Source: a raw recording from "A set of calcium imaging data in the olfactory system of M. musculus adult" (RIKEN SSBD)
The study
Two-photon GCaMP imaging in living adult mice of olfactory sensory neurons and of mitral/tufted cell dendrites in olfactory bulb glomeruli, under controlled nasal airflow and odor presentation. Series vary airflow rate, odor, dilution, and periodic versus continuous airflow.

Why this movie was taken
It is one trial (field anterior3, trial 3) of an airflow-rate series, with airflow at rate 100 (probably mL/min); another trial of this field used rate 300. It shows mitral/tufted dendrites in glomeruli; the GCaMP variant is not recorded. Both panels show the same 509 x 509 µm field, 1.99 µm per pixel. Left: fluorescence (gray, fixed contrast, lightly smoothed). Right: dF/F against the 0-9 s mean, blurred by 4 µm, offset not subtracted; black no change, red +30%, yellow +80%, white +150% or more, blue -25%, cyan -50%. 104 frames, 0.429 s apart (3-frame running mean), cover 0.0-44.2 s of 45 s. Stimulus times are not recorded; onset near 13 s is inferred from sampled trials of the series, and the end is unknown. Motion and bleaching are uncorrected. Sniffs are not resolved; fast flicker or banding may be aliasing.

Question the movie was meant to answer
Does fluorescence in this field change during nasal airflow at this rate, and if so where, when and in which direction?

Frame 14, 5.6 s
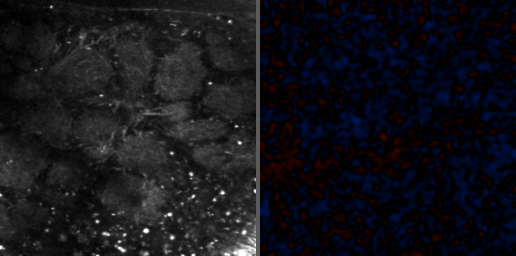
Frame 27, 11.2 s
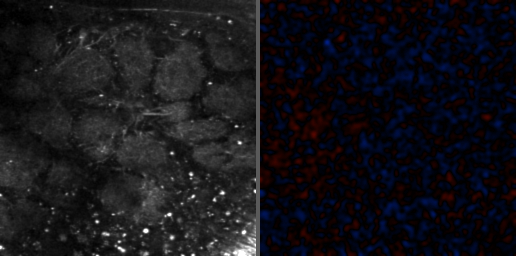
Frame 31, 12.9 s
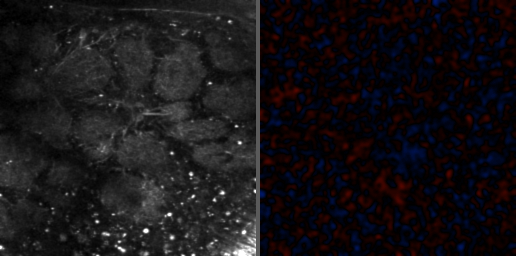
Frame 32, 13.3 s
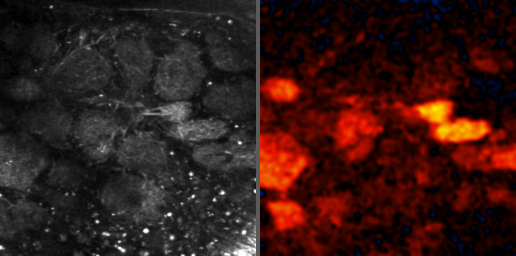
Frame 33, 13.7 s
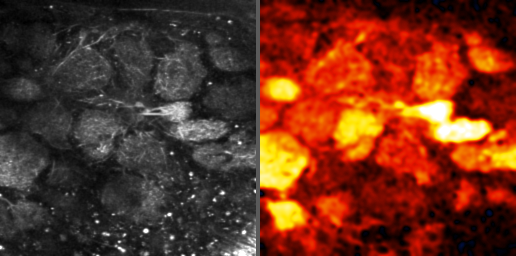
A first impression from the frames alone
One dendritic process flashes repeatedly, before and after the main response. The notes treat the streak at 9-10 s and 17-18 s as two events. The contact sheets show a small elongated rise at the same place and orientation at 2.1 s, 8.6-9.9 s, 17.2-18.0 s, and more weakly at 22.3-23.2 s and 32.6-33.9 s. It is absent in most sheets between (3.4, 4.7, 6.0, 11.2 s) and hidden by the glomerular response at 13.7-15.9 s. Visible episodes are spaced roughly 5-10 s apart, and at least two precede the inferred airflow onset. In other work external tufted cells and some juxtaglomerular interneurons fire intrinsic bursts, but usually faster, so this could be a slow intrinsic event, aliased bursting, or one cell with private input. It would be a single cell active independently of its glomerulus. A process moving slightly in and out of focus is the main alternative.

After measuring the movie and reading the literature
One thin nerve process flashes on its own
In a living mouse's smell centre, one thin process inside a single glomerulus brightened briefly five times in 45 seconds, usually while its surroundings stayed quiet, and the same spot brightened again in a second trial, although slight focus changes were not fully ruled out.

Olfactory bulb glomeruli pool the dendrites of a few dozen output cells, and here most brighten together when air enters the nose at about 13 s. The first reader saw a short slanted streak in one large glomerulus flash at other times. The streak is real. Two tests the claim needs could not be run: depth was not recorded, and neither was breathing. A proxy for depth follows the process weakly near it in this trial (r=0.35, 5% by chance), and local sharpness follows it in the second trial (r=0.45). Each fails in the other trial, so slight focus change is unlikely but not excluded.

A strip over the process, compared with flanking strips, has five upward peaks outside the response, at 2.1, 9.4, 17.6, 22.7 and 33 s, and no comparable dips. They are 5.6-12 times the quiet noise. A shape learned from four events finds the same place, best in the field, for the fifth in 5 of 5 cases. The tissue drifts less than 0.4 pixel, and registration changes nothing. By size alone the site is only moderately rare: 1.0% of positions in this trial and 2.65% in the second do as well.

In the second trial, 3 of 5 events match the learned shape clearly, and two weakly. The process is fainter there and its brightest part lies about 8 pixels along, so the plane may differ. Frozen frames rule out using its largest event.

Independence from the glomerulus is partial. In 8 of 10 events over both trials the rest of the glomerulus rose less than 3%; counting a rise just before the 22.7 s event, it is 7 of 10. The apparent dip during airflow comes mostly from how dF/F is computed. Averaging over three frames broadens the events but could not place them repeatedly on one oriented line.

The simplest account is irregular bursting of one mitral/tufted dendrite. Cell identity, spikes as the cause, and intrinsic versus private input are all untested. Mitral cells in slices burst between silent periods (PMC8982644), and bulb units keep firing when the nerve is blocked (PMC3166066), so this is ordinary in kind. Imaging has described glomerular neuropil as free of spontaneous transients except with deep breaths (PMC3578271), so seeing it in one process in vivo is the modest addition. One process in one field supports no wider claim. Pre-airflow events fall at similar times in both trials (r=0.77, 3%), which may be coincidence. The source paper was not found.

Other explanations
Small z motion: about 12%. For: z proxy 0.35 near the site in the main trial (5%) and sharpness 0.45 in the 300 trial; both could also follow from shared activity. Against: no whole-field link, -0.07 locally in the 300 trial, -0.23 sharpness in the main trial, no paired loss, upward events only.
Sniff-locked bursting aliased by slow scanning: about 8%. Cannot be tested: no breathing record, no faster scan. Against: irregular intervals, surround not modulated alike. PMC3578271 saw neuropil transients only with deep breaths.
Glial or interneuron process: about 5%, only if labelling is not M/T-restricted; not testable here.
Noise or selection: about 3%. Against: leave-one-out 5 of 5.
Private synaptic or centrifugal input: a mechanism within the leading reading, not separable.
Trial-locked cue: about 10% that it contributes (overlaps the others). Pre-airflow traces of the two trials correlate 0.77, 3% by circular shift (1 of 29), on two events per trial. Post-airflow they correlate -0.27.

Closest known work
Nearest: PMC8982644 (opened, passages): mitral cells in rat slices fire spontaneous bursts separated by silent periods, heterogeneous between cells. Same: irregular bursts in single output neurons. Differs: slice electrophysiology; the passages read do not give intervals of 5-10 s. Left as new: one process seen doing so inside a glomerulus in vivo.
PMC3166066 (opened, passages): spontaneous activity of rat main-bulb units in vivo survives olfactory nerve block. Differs: units, no imaging.
PMC3578271 (opened, passages): about 90% of odor-responsive juxtaglomerular neurons fire without odor, yet glomerular neuropil shows no spontaneous calcium transients except with deep breaths. Differs: dye loading, whole neuropil.
PMC13116878 (opened, passages): awake glomeruli have ongoing activity, similar among elements of one glomerulus. This process is a contrast.
PMC10023654 (opened, passages): spontaneous calcium transients in adult-born juxtaglomerular cells. Differs: interneuron somata.
PMC7244196 (opened, passages): infra-slow mitral bursting in the accessory bulb, synchronous in ensembles.
PMC6597857 (opened, passages): diverse M/T responses to each inhalation; odor-evoked.
PMC3610170 (opened, passages): M/T imaging in anesthetized and awake mice; population level.
PMC5890244 (not opened, abstract only): sister M/T cells respond differently to odors.

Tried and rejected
X-y motion: rejected. Focus: not fully rejected; sharpness, pattern match and a z proxy give mixed results. Airflow suppression of the process: not shown. Soma-like body at (82,34) as its cell body: r 0.26-0.28, not established. Correlated glomeruli elsewhere in the main trial: probably shared decay after the response. Trial locking: left open. Another possible flashing site near (154,63), also listed near (153,70) in the 300 trial, was not followed up.
Processing: the 3-frame running mean widens events and would turn a one-frame flash into about 1.3 s, so the 2 s width is an upper bound; it could not create repeated events at a fixed oriented place. dF/F display scaling was avoided by using the grey panel, which is itself smoothed, 8-bit and gamma-coded. Raw frames were not available. Event and baseline frames for the maps were chosen by hand; the threshold peak list was not.

